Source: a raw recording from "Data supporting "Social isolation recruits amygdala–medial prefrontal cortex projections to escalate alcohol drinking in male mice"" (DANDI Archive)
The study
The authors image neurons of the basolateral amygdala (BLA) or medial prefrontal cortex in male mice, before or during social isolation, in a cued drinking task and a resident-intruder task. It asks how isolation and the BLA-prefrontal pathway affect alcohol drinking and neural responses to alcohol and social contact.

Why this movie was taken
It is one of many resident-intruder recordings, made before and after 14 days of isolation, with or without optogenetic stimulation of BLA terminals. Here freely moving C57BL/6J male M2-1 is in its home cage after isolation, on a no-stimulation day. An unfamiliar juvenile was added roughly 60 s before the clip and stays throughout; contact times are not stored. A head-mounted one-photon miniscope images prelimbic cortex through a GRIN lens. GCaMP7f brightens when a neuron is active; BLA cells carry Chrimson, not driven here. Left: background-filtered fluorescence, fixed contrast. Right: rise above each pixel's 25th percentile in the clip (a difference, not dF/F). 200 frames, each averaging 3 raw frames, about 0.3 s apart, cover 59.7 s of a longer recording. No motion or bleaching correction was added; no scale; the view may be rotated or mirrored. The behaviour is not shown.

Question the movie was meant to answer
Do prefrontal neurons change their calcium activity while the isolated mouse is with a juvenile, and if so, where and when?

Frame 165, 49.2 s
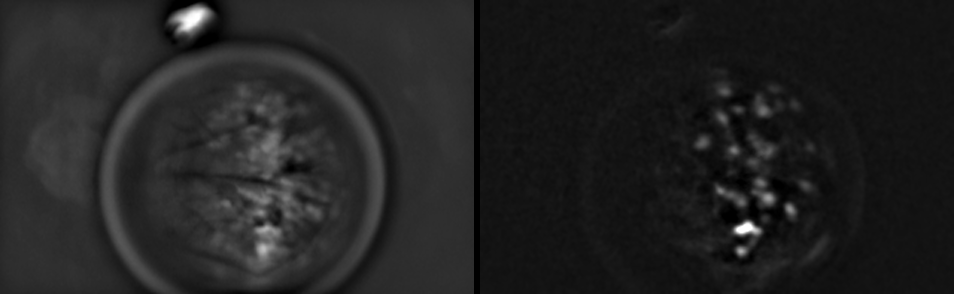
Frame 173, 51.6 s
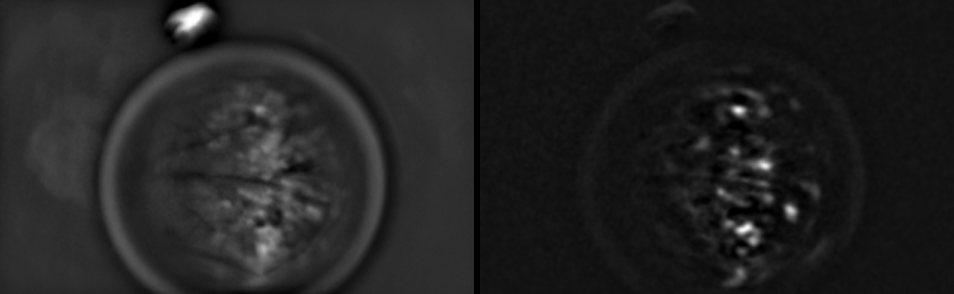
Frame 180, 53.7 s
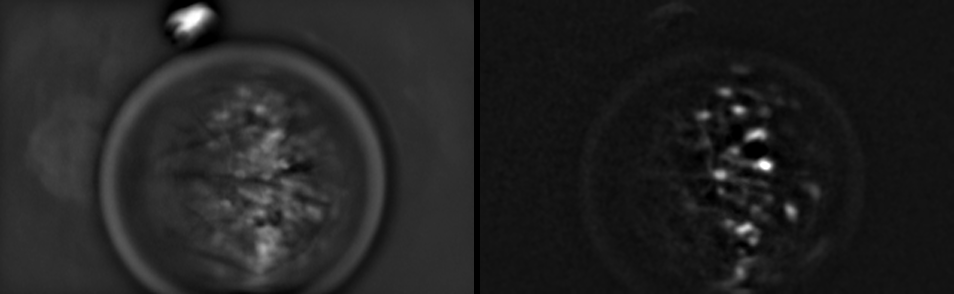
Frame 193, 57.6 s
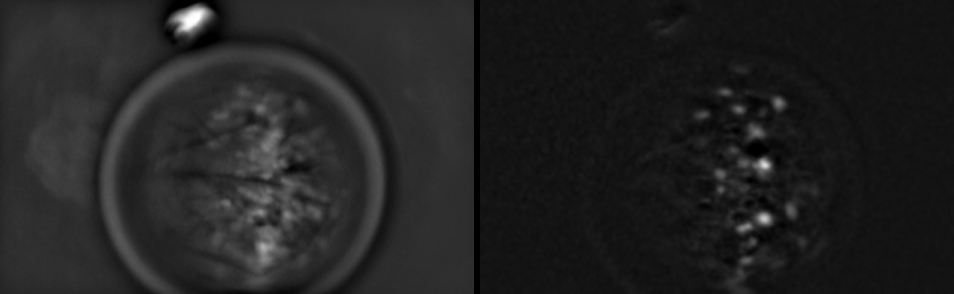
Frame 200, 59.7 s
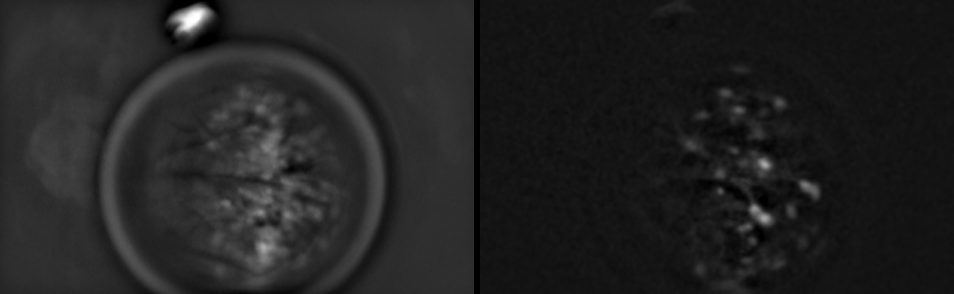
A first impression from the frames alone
A soma-sized dark spot sits where the dominant neuron of 7-20 s had been. Frames: a round, sharply bounded spot below baseline is present by about 53 s, persists to 57.9 s and is gone by 59.7 s. By eye in the close-ups it coincides with the neuron that fired strongly from about 7 s, was still visible near 20 s and was bright again at 25.5 s. The notes put the darkness down to background filtering between bright neighbours. Yet it stays black and round while the arc fades and the cell beside it loses over 40 percent. Inference: this neuron may fall below its own usual calcium level while its neighbours fire, through local inhibition or loss of tonic drive. Filter undershoot remains a strong alternative, because the spot does lie between two bright signals.

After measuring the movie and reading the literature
Dark spot is mostly fading and filtering
A dark round spot that looks like one prefrontal neuron being silenced really does sit on that neuron, but nearly all of it can be accounted for by fading of an earlier glow, dark halos that image filtering puts beside bright neighbours, and a display that shows any small drop as solid black.

The dark spot is in the pixels, on the neuron that fired at 7-20 s: peak (276,151), minimum (276,152) [3]. Lateral motion cannot make it [3, 4]. This is one neuron in one episode. It is deepest near frame 180 and vanishes at 198-200 because the same neuron brightens again [4, 28].

Two things must be said first. The decisive test, unfiltered frames with source separation, could not be run. And measured from the first seconds of the clip, a small deficit survives correction: 4-11% of the neuron's event by footprint fit [14], 12-17% by a simpler fixed-weight correction [29].

Still, active inhibition is not needed. The neuron was already low, about 86, at frames 150-154; it then shared a modest glow of about 92 with a partner signal, and that glow began to fade near frame 165, before the arc lit at 178 [4]. Active neighbours do the rest. The stored movie is spatially filtered, and cells that light up alone are ringed by negative values [6]. A model fitted to three such events predicts -1.8 to -4.6 units here, depending on the filter assumed [7]. It fails for one of two partner events (+0.28 seen, -0.84 predicted) [7]. Dips of this relative size beside a newly active cell are common: 17 of 29 onsets in this movie have one at least as deep in some direction [29]. With the partner weight learned only from frames 145-164, and undershoot weights fixed from isolated events, the later trace is predicted with residuals of -0.5 to +2.4 at eight frames: nothing is left to explain as a fall [29]. Against frames 150-154 the corrected drop is zero within noise, where noise hides anything under about 9% of an event [14, 22, 29].

The excerpting and display made the spot striking. Each pixel has its own 25th percentile of this one-minute clip subtracted, and values below -2.6 are black. The dip reaches -7.2 and is still -4.1 at frame 194, so it looks unchanged while it relaxes by about 40% [7, 28]. Averaging three raw frames would not create it (inference). Soma-sized black blobs appear in all six movies: 80, of which 68 lie by a bright source and 45 on pixels bright at another time, above random points in every movie [29]. They show that this appearance is common; I did not test whether each is an artefact.

The source paper's passages do not describe this spot. It keeps negative traces to capture decreases in firing and counts inhibited neurons [27]; whether its input had this filtering is not established. The nearest paper, on CNMF-E, already shows that filtering distorts footprints and that other extraction methods leave negative dips around cells [24]. Behaviour is not stored, so no link to social contact can be tested.

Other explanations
(Overlapping, do not sum to 100%.)
(a) Filter undershoot alone, about 15%. For: recovery of +2.3 as neighbours fade [6]. Against: the fitted model gives only about 35-60% of the depth from early baselines [7]; in one of two partner events the neuron's disk changed +0.28 where -0.84 was predicted [7].
(b) A real fall below tonic calcium (inhibition or lost drive), about 15% for some contribution. For: 4-17% of event amplitude below the pre-event level after correction [14, 29]. Against: the neuron was already low at frames 150-154, no deficit remains against that period [14], and none out of sample [29]; the dip during the cell's onset is diffuse and extends over the partner side [6].
(c) Focus or axial shift, about 3%: lateral motion is excluded [3, 4], axial is not.
(d) Blood-flow or absorption change, about 3%: not testable at one wavelength.

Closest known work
Nearest: PMC5871355 (CNMF-E; passages opened [24]): same modality; spatial filtering distorts footprints, and PCA/ICA components show negative dips around neurons. Differs: not this dataset, and not a dip on a previously active cell.
PMC7815594 (passages opened [23]): negative deviations can be real inhibition, and background subtraction risks spurious ones; zebrafish data and simulation.
PMC13633117 (passages opened [27]): source; keeps negative transients, reports pooled inhibited cells.
PMC7529241 (abstract only, not opened [26]): Social-OFF cells in insular cortex, the nearest biological analogue.
Left as new: only the worked example that percentile subtraction plus filtering puts dark blobs preferentially on formerly active cells.

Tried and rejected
Lateral motion [3, 4]. Arc-triggered switch-off: the fall starts near frame 165, the arc at 178 [4]. Undershoot as sole cause: too shallow from early baselines [7]. Coincidence with an active cell as evidence of inhibition: 45 of 80 blobs do this [29]. My first injection check [22] was linear by construction and proved nothing; it was redone through the full correction [29]. The in-sample regression (R2 0.95 [22]) includes the partner as predictor, which overlaps the neuron, so I rely on the out-of-sample version [29]. The filter fit sits on the edge of its grid (a=1, s=18), hence the range over alternatives [7]. The larger-than-elsewhere dip toward the neuron at the cell's onset (about -5 to -6 [22]) looked like evidence for inhibition until 17 of 29 onsets matched it in relative depth [29]; some of those also have real neighbour changes.

